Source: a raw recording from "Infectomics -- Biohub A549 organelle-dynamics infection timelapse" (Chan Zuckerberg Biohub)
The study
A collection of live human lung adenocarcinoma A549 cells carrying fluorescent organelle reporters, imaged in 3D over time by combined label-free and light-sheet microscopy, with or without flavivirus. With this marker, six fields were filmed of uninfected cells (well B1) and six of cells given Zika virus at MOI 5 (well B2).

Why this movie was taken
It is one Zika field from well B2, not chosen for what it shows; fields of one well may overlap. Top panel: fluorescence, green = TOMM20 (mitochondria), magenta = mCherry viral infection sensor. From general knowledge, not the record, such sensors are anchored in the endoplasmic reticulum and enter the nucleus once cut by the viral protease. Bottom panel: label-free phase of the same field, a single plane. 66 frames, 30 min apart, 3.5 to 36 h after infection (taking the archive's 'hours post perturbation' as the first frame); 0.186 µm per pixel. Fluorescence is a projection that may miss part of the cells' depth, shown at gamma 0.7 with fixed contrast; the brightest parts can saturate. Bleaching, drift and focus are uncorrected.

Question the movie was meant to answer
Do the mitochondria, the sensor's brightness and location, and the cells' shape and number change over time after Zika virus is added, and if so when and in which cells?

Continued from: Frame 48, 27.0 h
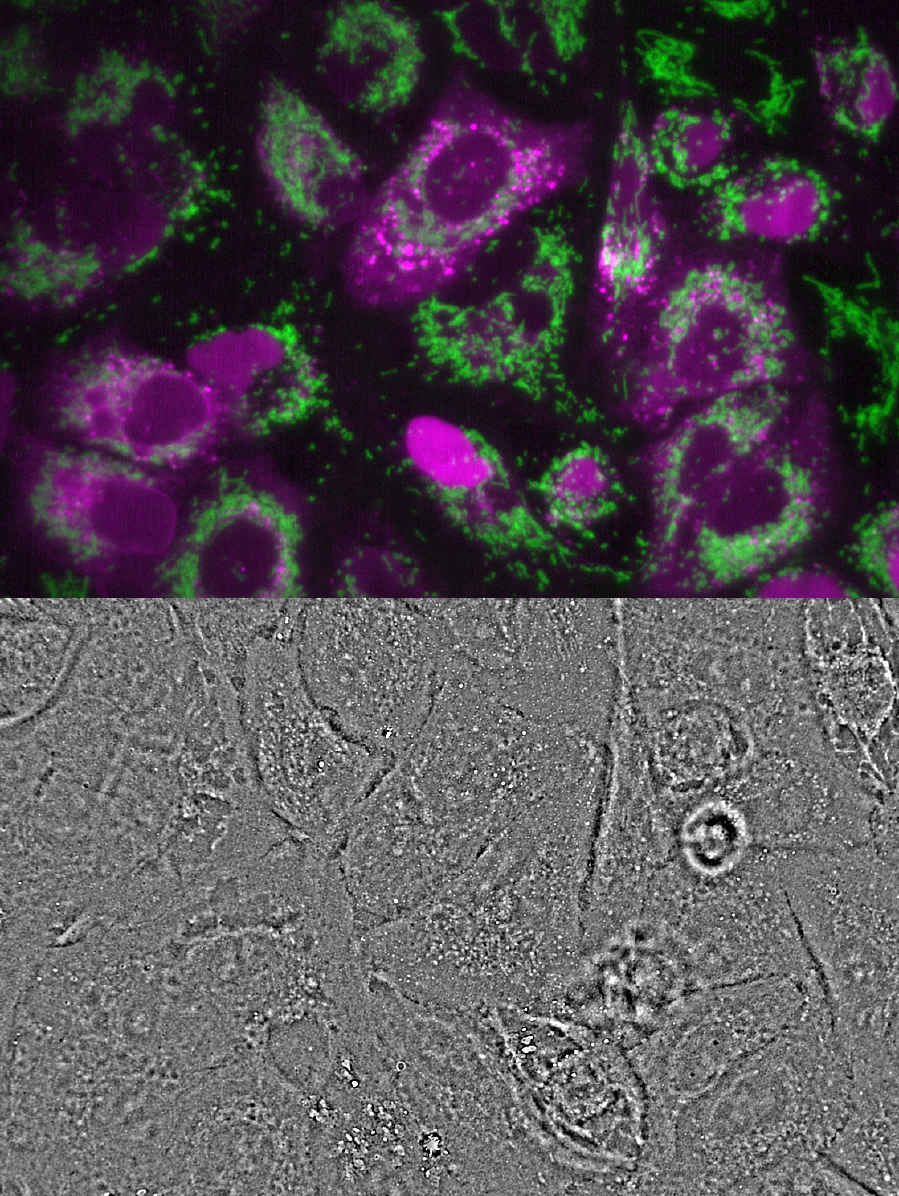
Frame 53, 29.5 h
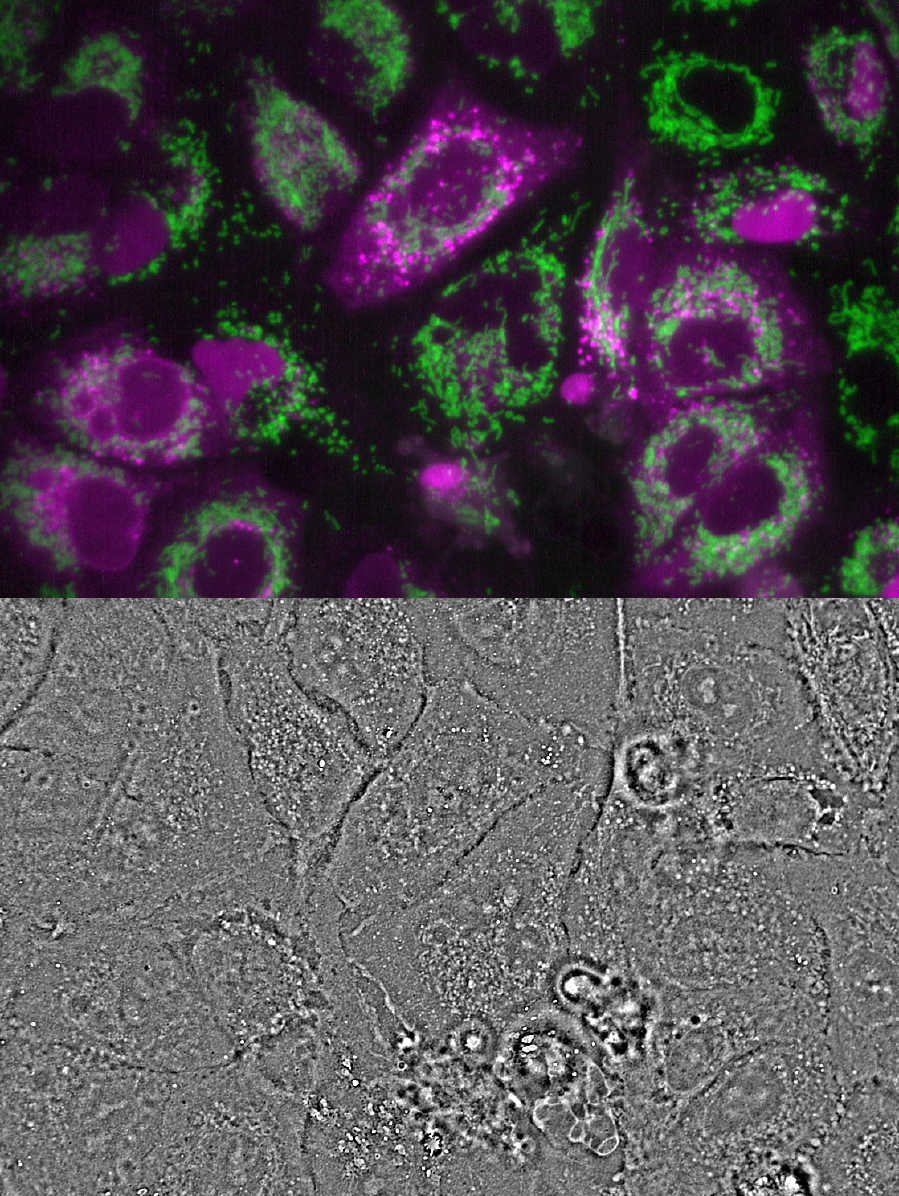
Death now takes several long-standing protease-positive cells, with very different time courses. The brightest-nucleus cell holds its large, sensor-filled nucleus through 28.5 h, then collapses by 29.0 h. Its nucleus shrinks abruptly, its mitochondria crumple, and by 29.5 h only a small remnant lies in debris, about 15 h after its first signal. The slowly vacuolating elongated cell keeps nuclear sensor and TOMM20 until 29.0 h. By 29.5 h both are gone from view and a refractile ball with clear blisters remains, suggesting final membrane rupture and probably detachment.

Beside the upper corpse, its sensor-filled sister collapses by 27.5 h and the sensor fades to haze by 28.5 h, consistent with leakage. A sensor-positive cell at the lower edge also crumples from 27.5 h. The right-hand bright-nucleus cell begins to vacuolate: granules line its nucleus at 28.5 h and small clear spaces open at both ends by 29.0-29.5 h.

The lower cluster corpse shows a round sensor-bearing body from 28.0 h, so its signal was not entirely lost at 27.0 h.

The nearby sensor-poor cell spreads into vacated space, its mitochondria forming a dense tubular ring. The vacuolated cell survives with a dim nucleus, strengthening the link between protease activity and death.

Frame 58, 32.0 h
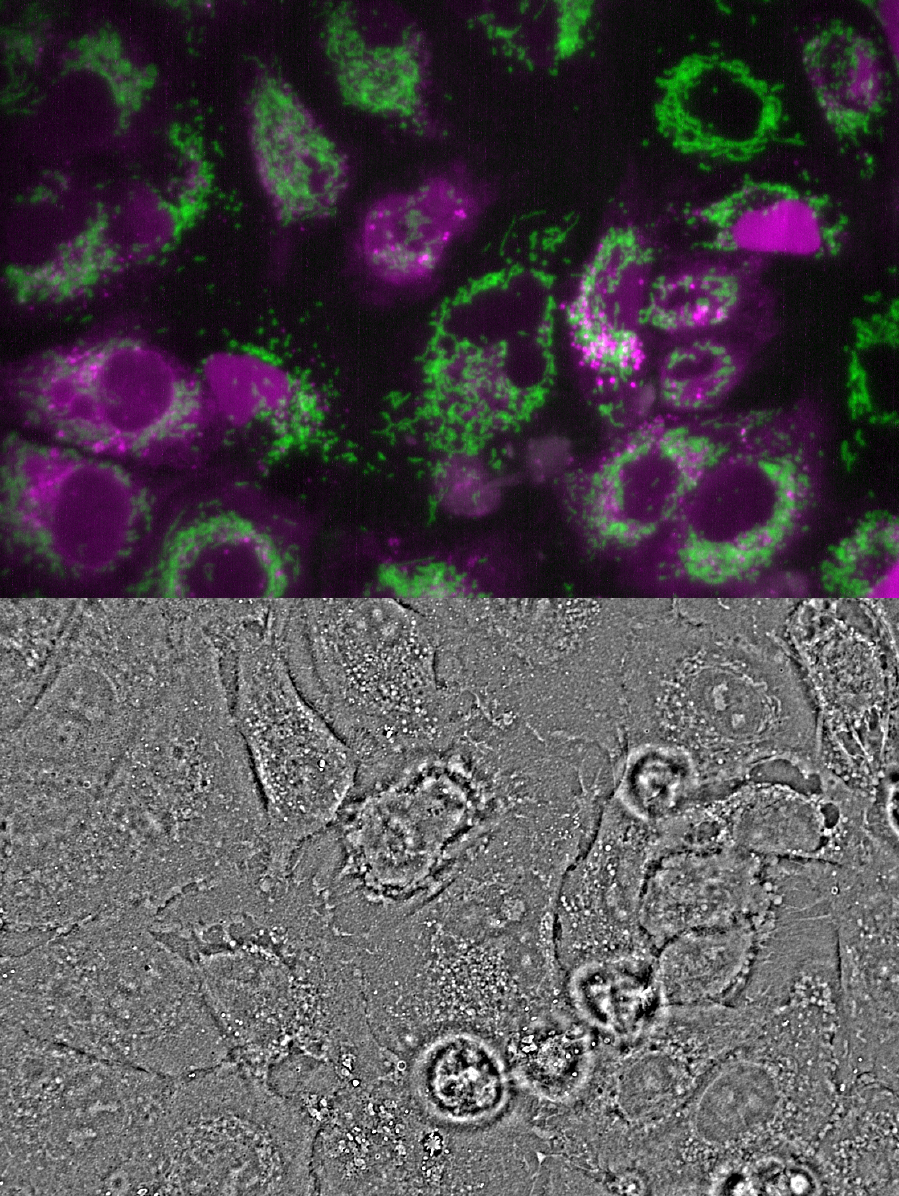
Division and death proceed side by side. In the lower right cluster, a sensor-bearing cell with a dim nucleus rounds up by 31.5 h, its mitochondria ringing a dark core, and by 32.0 h two compact daughters share the network. Cells without detectable protease can therefore still cycle at 32 h.

The large puncta-rich cell with a dim nucleus stays spread until 31.0 h. Its mitochondria and puncta then move across the nuclear area, and by 32.0 h it has pulled into a small body with a blebbed rim. Mitosis and early death both remain possible; if it dies, dim nuclei would not guarantee survival.

The right-hand bright-nucleus cell keeps a filled nucleus while its clear spaces merge by 30.5 h into a scalloped compartment along one side, probably swollen ER or fluid-filled gaps left by retraction. Its sister at the far upper right starts to lose nuclear sensor by 32.0 h.

The brightest-nucleus cell's remnant loses its compact sensor core by 30.0 h, leaving haze in a body that rounds, as leakage predicts. Beside it, probably the elongated cell's remnant shows TOMM20 again by 30.0 h and a sensor core by 30.5 h, so its loss at 29.5 h was partly a depth effect; both then fade.

The left bright-nucleus cell persists with dot-like mitochondria, while sensor-poor cells keep tubules.

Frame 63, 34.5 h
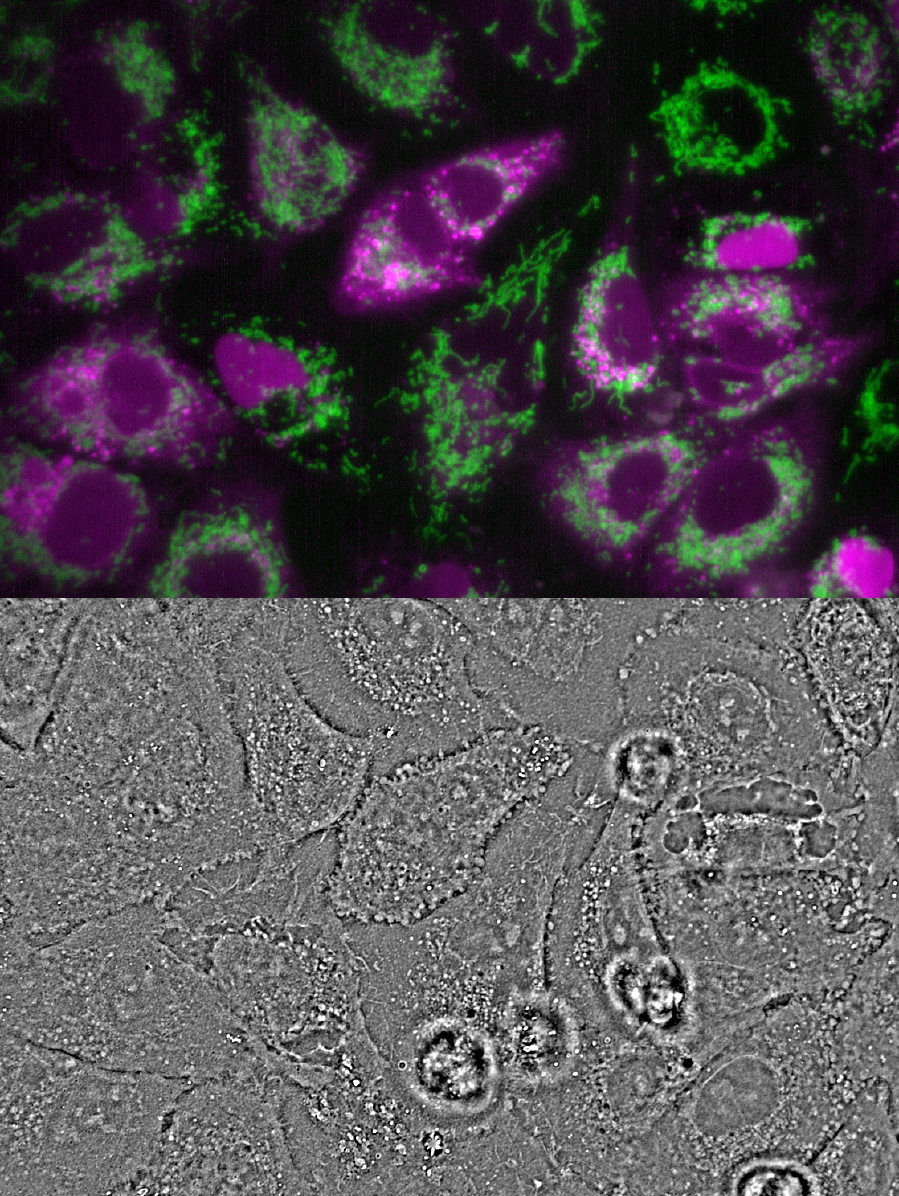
The puncta-rich cell was dividing, not dying. By 32.5 h it has become two rounded bodies, each with mitochondria and sensor puncta, which spread side by side into a long, flat outline. A dark line between their sensor-filled cytoplasms persists through 34.5 h, so cytokinesis looks complete although phase shows little border; their outer margin stays beaded with small blebs. Both nuclei stay dim, so one of the strongest sensor expressers has passed through mitosis without detectable protease. The lower right cluster's daughters also flatten by 33-34.5 h, each keeping a share of the network and puncta.

The right-hand bright-nucleus cell goes on vacuolating. Its nucleus stays filled while its mitochondria draw in close around it, and the scalloped clear spaces first seen at about 29 h enlarge along one side and at both ends. These may be swollen ER vacuoles like those in the elongated cell before it died, although gaps left by retracting cytoplasm could look similar. Its far upper-right sister loses about half of its nuclear sensor between 31.0 and 32.5 h yet stays attached, so leakage or loss of sensor can precede detachment. The left-hand bright-nucleus cell persists.

The corpses stay refractile while their sensor haze fades further, as leakage predicts. Sensor-poor cells still hold long tubules.

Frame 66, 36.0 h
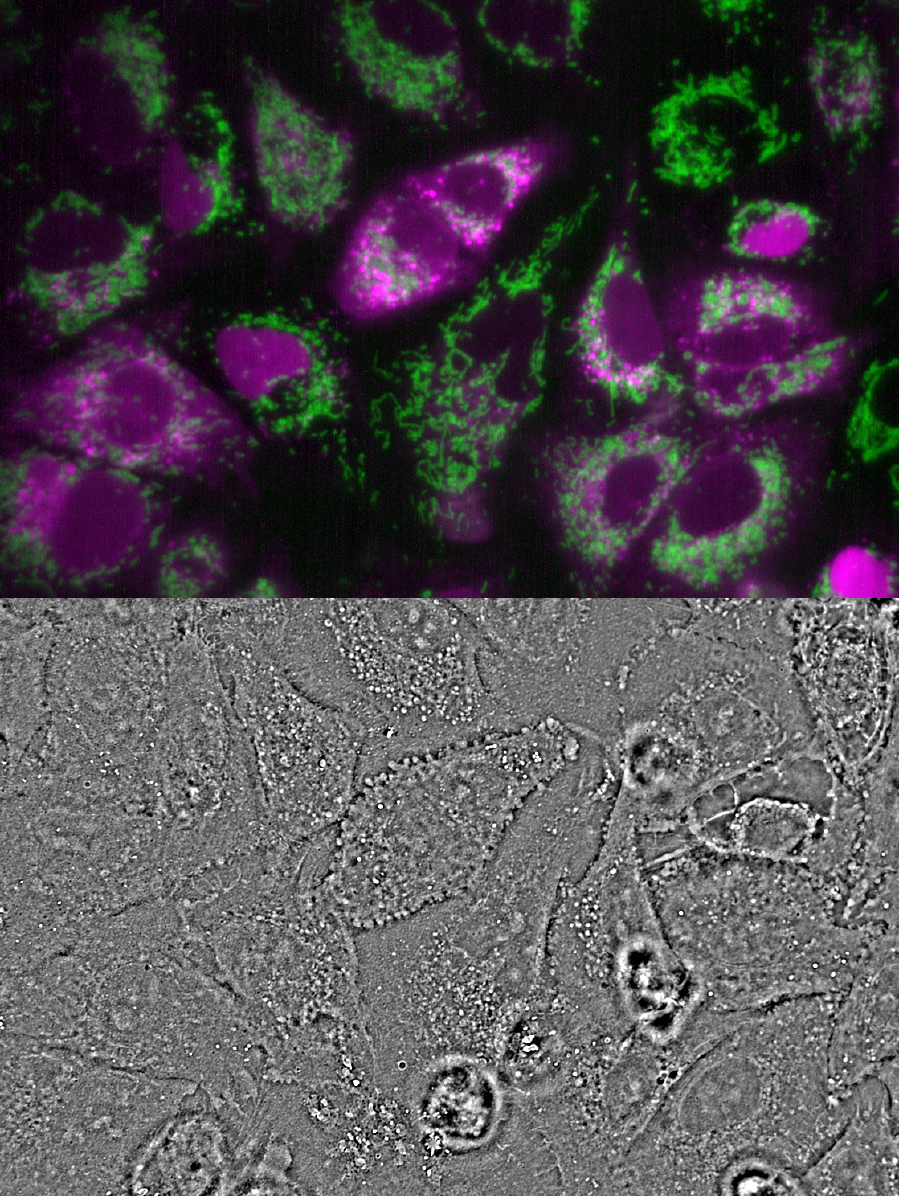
The right-hand protease-positive cell is failing along the course the elongated cell took. Its scalloped clear spaces merge by 35.0-36.0 h into a few large compartments crossed by thin strands, while its nucleus shrinks and its mitochondria close into a tight ring. Fusing ER-derived vacuoles are my guess, though retraction leaving strands would look similar. Its nucleus keeps the sensor, so complete rupture is unlikely.

At the lower right edge, another cell now carries the field's brightest nucleus, still brightening at 35 h, while its mitochondria shrink to a small fringe. The left-hand bright-nucleus cell persists with dot-like mitochondria. At the lower edge, a dim-nucleus cell contracts from a broad mitochondrial ring, rounding with retraction fibres at 35.5 h, and by 36.0 h two refractile bodies with small mitochondrial patches occupy its place. Division is likely, but the field's edge cuts it off. The puncta-rich cell's daughters keep dim nuclei, and a sensor-poor cell rearranges long tubules around its nucleus.

Overall, nuclear sensor appears cell by cell from about 12-14 h and often precedes death by hours, while dim-nucleus cells keep dividing. This field alone cannot prove a viral cause.

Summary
Zika replicates on ER membrane, and its protease should cut an ER-anchored sensor so that the freed part enters the nucleus, as in a published reporter of this kind (PMC9640912). At 3.5 h the A549 cells kept sensor in cytoplasm and puncta, with only dim nuclear signal, and their TOMM20-marked networks already ranged from long tubules to dense clumps. Until about 12 h they mainly spread, moved mitochondria and divided. The first candidate nucleus brightened at 12–14 h and was convincing by 16 h; others followed one by one, with about ten filled at 21 h, including both members of two sister pairs. Some of these cells shortened or swelled their mitochondria. Deaths began around 22.5–24 h and continued to 29.5 h, either by abrupt collapse or slow vacuolation; two more positive sisters vacuolated from about 24.5 and 29 h and were still attached at 36 h. Cells with dim nuclei, including a strong sensor expresser, kept dividing to at least 32 h. Sensor-poor cells kept tubules, but their infection state is unreadable.

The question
Partly answered. Sensor moves and brightens in a subset of nuclei: compare 7.5 h, without convincing entry, with 14.0 h (the flat cell below the vacuolated one and its elongated neighbour) and 21.0 h (about ten nuclei). Mitochondria fragment or swell in several of these cells, especially at 19.5–24 h, but short pieces and small rings also occur in dim-nucleus cells, so the link is an association. Cells shrink, vacuolate and become refractile from 22.5 h; corpses stand out at 36.0 h. About ten divisions and at least six deaths occurred, all six in cells with sensor-filled nuclei, but movement across the field edges prevents a true count. In three uninfected fields the same measure found no filled nucleus at sampled times to 33.5 h and one candidate at 36 h, whereas a second Zika field gained up to six from 13.5 h. This supports a viral cause for nuclear sensor, but mitochondria and deaths were not counted in the controls, and fields of one well are not independent replicates.

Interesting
1. Protease-positive cells seem to die by two routes. The brightest-nucleus cell collapsed within about 30 minutes, whereas the elongated cell vacuolated for some six hours and its right-hand counterpart for seven without yet dying. This could separate apoptosis or rupture from paraptosis-like ER swelling, which has been described for Zika (PMC8835863). I am confident of the different time courses, not of the mechanisms. An ER-lumen marker, a caspase reporter and caspase inhibition would test it.

2. Many cells kept dim nuclei for 36 h, although MOI 5 should nominally reach nearly all of them. They may have escaped infection, restricted replication (type I interferon strongly restricts Zika in A549 cells, PMC7290589), or carried poorly cleaved sensor; the strongest expresser held much of its sensor in puncta. I am fairly sure of the pattern. Staining the same cells for viral RNA, NS3 and interferon-response proteins would distinguish these.

3. Nuclear sensor runs in sister pairs. Both daughters of two divisions at 14.0 h filled within about two to four hours, and one daughter of the left-hand division at 11.5 h filled clearly and its sister faintly. The mothers were probably infected before dividing, so early infection does not block mitosis; yet no cell divided after its nucleus had clearly filled. Within one pair both sisters died, 23 and 27.5 h; within another both vacuolated. Shared viral dose or shared cell state could explain this, and the numbers are small. Tracking lineages with a FUCCI reporter across infected and uninfected fields would test it.

